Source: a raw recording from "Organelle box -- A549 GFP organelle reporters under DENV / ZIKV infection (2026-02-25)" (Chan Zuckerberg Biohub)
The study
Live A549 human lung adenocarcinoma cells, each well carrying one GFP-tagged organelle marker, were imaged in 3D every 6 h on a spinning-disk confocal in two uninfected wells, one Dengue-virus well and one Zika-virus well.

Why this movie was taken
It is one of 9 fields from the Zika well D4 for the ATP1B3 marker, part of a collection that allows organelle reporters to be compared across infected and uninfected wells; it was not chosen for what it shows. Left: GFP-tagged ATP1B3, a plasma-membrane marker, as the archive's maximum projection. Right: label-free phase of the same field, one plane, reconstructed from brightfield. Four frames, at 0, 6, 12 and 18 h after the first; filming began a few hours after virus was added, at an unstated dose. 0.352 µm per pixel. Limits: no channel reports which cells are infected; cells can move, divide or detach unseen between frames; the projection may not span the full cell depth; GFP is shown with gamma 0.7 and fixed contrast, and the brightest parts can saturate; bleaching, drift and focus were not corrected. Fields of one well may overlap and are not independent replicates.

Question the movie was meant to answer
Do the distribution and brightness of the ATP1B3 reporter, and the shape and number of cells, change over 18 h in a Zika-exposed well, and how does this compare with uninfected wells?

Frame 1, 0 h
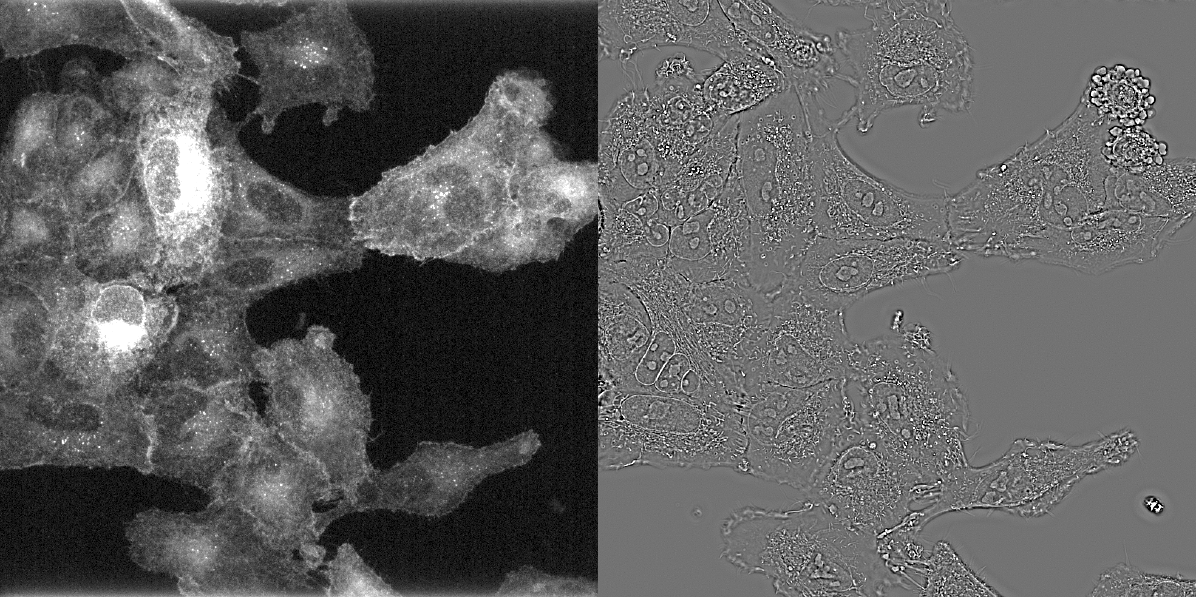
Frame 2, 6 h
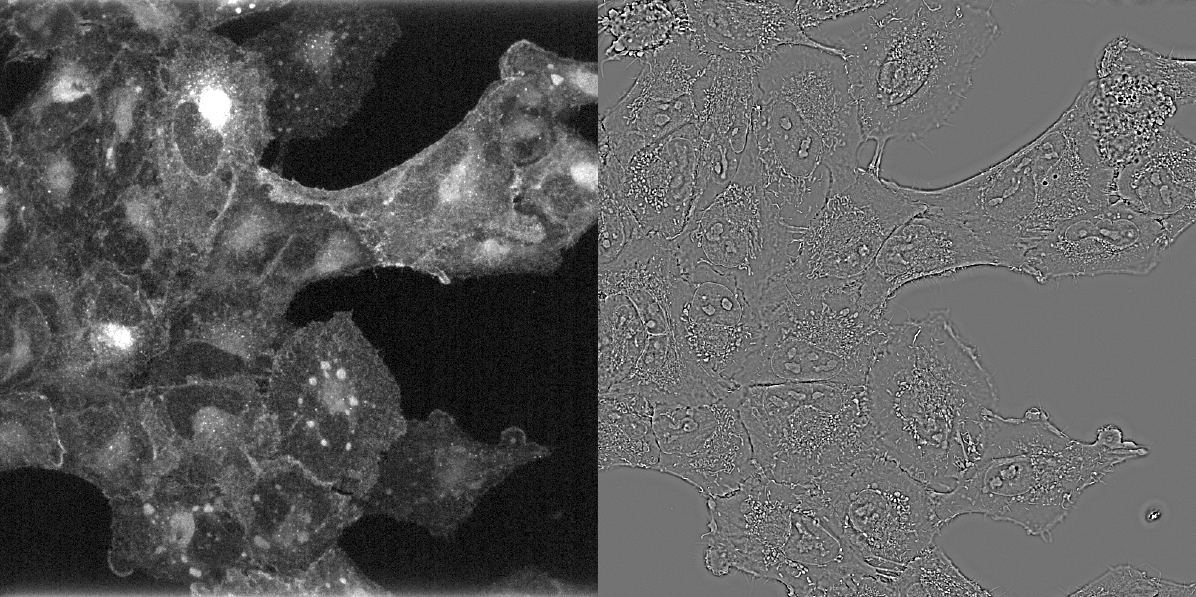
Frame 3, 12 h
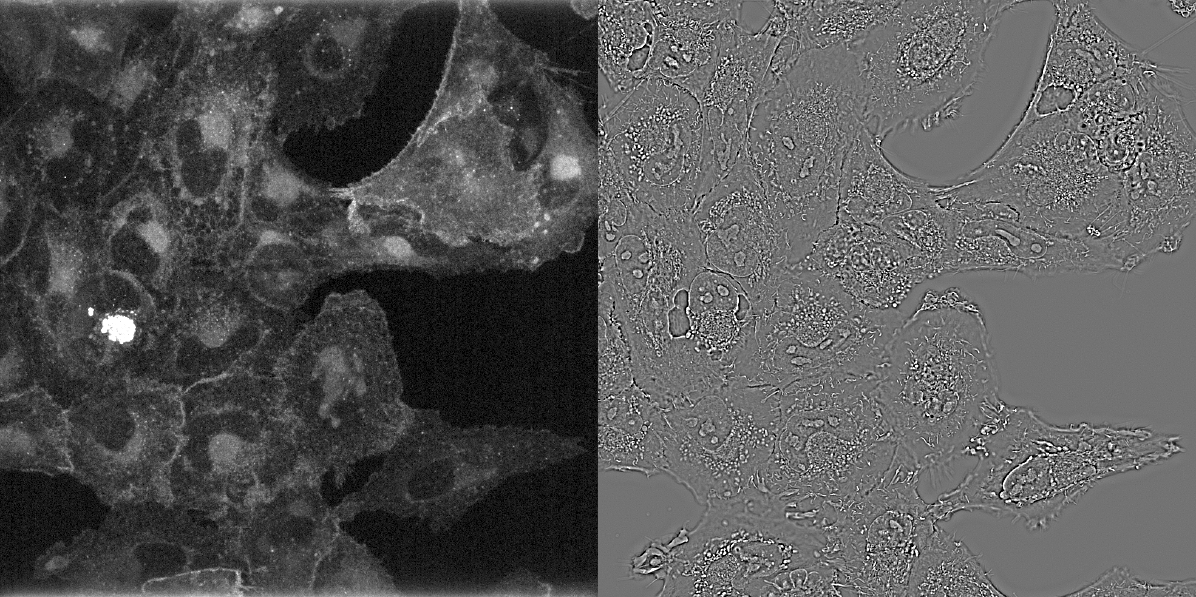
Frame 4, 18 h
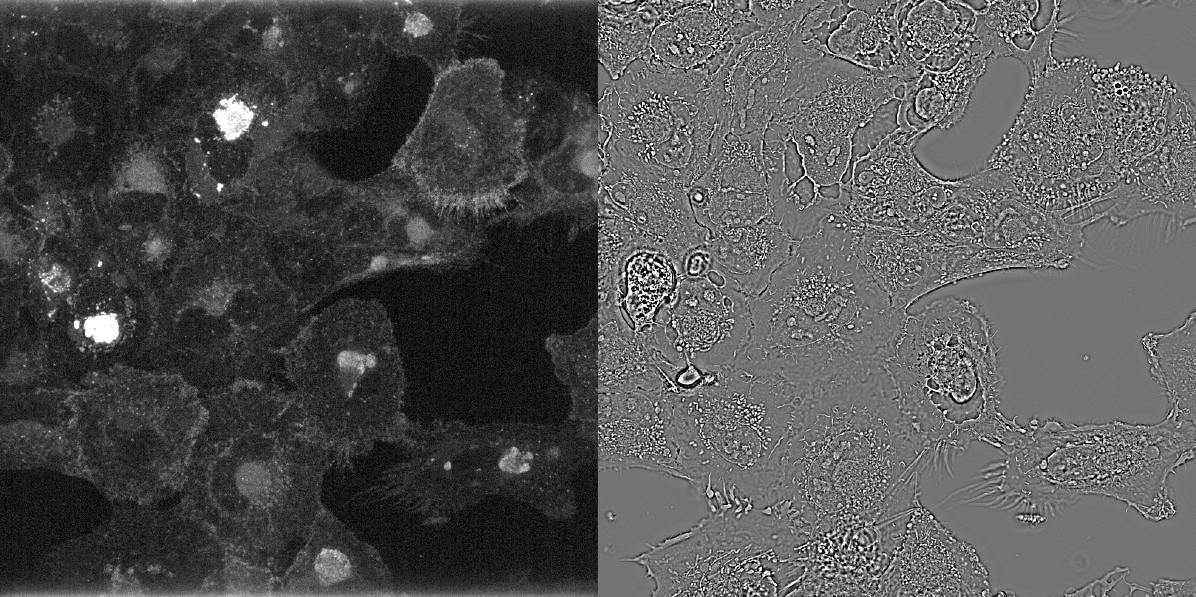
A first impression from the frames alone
One cell loses its internal ATP1B3 store, then rebuilds a saturated store within 6 h. Seen: the saturated mass shrinks by 6 h, is only a dim patch against an indented nucleus at 12 h, then returns saturated at 18 h with scattered bright puncta, while the surrounding sheet continues to fade. Inference: the recovery runs against the population trend. Fresh synthesis that cannot be exported, convergence of endocytosed reporter, or recovery of GFP fluorescence after neutralization of acidic compartments could each do it. The last would reveal reporter already present rather than new protein. Identity rests on position and two nucleoli across 6 h gaps.

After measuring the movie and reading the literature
Fading protein cluster re-brightens in one contracting cell
In one cell of a Zika-exposed dish, a bright internal patch of a tagged surface protein faded by 12 hours and by 18 hours was again very bright, smaller and grainy beside the same nucleus, while the cell pulled in its edges; whether this is old material squeezed together or a new supply could not be told.

The observation holds for one cell in one of six movies. Its ATP1B3-GFP mass is saturated beside the nucleus at 0 h, smaller at 6 h, a smooth dim patch at 12 h, and saturated again at 18 h. Phase settles identity: the same compact and two-lobed nucleoli throughout, and the mass in the same nuclear indentation from 6 h on. Area above a fixed grey level goes 3632, 1210, 0, 1002 px while the field median falls by more than half. Fixed display scaling, and sharp neighbours at 12 h, argue against artefact; saturation and maximum projection still limit every total, and partial loss from the projected depth is not excluded.

"Rebuilds" is untested. The 0 h label is diffuse and lights the nuclear rim; the 18 h mass is compact and granular with puncta, 6.2 times its surroundings against 2.1 at 6 h. The cell has shrunk by about 40% in hand outline, with folds and empty pockets at its edge.

Does signal move or increase? In a fixed disc the hot mass gains 1023 units while the rest loses 1040, as transfer would give. But saturated pixels make 1023 a minimum, so the disc total, 2360 then at least 2344, probably rises. The hand outline says 2230 then at least 1749; signal above neighbours says 858 then at least 1205. These disagree. I favour condensation of residual reporter during contraction at 45%, lowered from 60% because the disc test shows a gain against the fading field.

Relatives exist but are not repeats. The lower-left cell passes from a diffuse to a compact granular mass with similar pockets about 6 h earlier, and a ZIKV_0 cell compacts on rounding. Rises above 1.3x from 12 to 18 h occur in 10 of 65 linked patches in three Zika fields, 1 of 27 in Dengue and 1 of 37 in two uninfected fields; only the target, 1 of 129, reaches 2x. These links were not verified by eye, and my automated dip detector missed the target, so I do not claim that dips are absent elsewhere. With one well per virus and no infection marker, the Zika excess is an association.

No paper accompanies the data. The nearest opened result is live convergence of ER clusters on a perinuclear compartment in Zika-infected HeLa cells. Perinuclear ER reporter also rises in Dengue infection, and pump beta subunit is retained in the ER under high CO2. What remains new is the dip and re-brightening of a pump-subunit reporter, in one cell, cause untested.

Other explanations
New synthesis that cannot be exported, about 20%. For: gain relative to the fading field and possibly in absolute terms. Against: compact granular form with puncta, unlike the diffuse 0 h pattern with a lit nuclear rim. Untested.

Endosomal, lysosomal or autophagic convergence, about 13%. For: granules and puncta. Against: nothing measured. Could overlap with condensation.

GFP recovery after loss of acidity, about 10%. For: would raise signal abruptly without new protein. Against: the 12 h patch is visible and smooth. Untested.

Autofluorescence of damaged material, about 7%. For: sharp granular signal in a contracting cell. Against: same site as the reporter mass. Untested, no empty channel.

Wrong cell, focus or depth, about 5%. Against: nucleoli, indentation, sharp neighbours. Partial depth loss not excluded.

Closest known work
Nearest, opened: PMC10754076 (passages read). ZIKV-infected HeLa cells with an ER-membrane marker form ER clusters that merge and converge on a large dense perinuclear replication compartment. Same: virus and dense perinuclear mass. Differs: ER marker, HeLa, confirmed infection. Left as new: a fading and re-brightening in one cell, with a plasma-membrane pump subunit in A549; not described in the passages read.

PMC9640912 (passages read): perinuclear ER reporter intensity rises over 20 h in DENV-infected cells. Differs: a rise, without the dip.

PMC7073107 (passages read): high CO2 retains Na,K-ATPase beta in the ER of alveolar cells, A549 used in part. Differs: no virus, no time course of one cell.

PMC7363852 (passages read): Na,K-ATPase inhibitors block ZIKV. Differs: no localization found.

Abstract only, not opened: PMC7708840, PMC3931630.

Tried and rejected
Wrong-cell identity: rejected by nucleoli and indentation. Global brightening or display change: rejected, field median falls on a fixed scale. Focus loss at 12 h: not supported, frame-level sharpness shows no dip beyond trend. First black levels in a check sampled cells and gave a negative total; redone in empty areas. Saturated-pixel counts did not separate conditions (556 px in an uninfected field at 12 h). Automated dip-and-recovery detector: missed the known case, so its negatives are not used. Pure conservation of signal: neither shown nor refuted; outline and disc totals disagree.

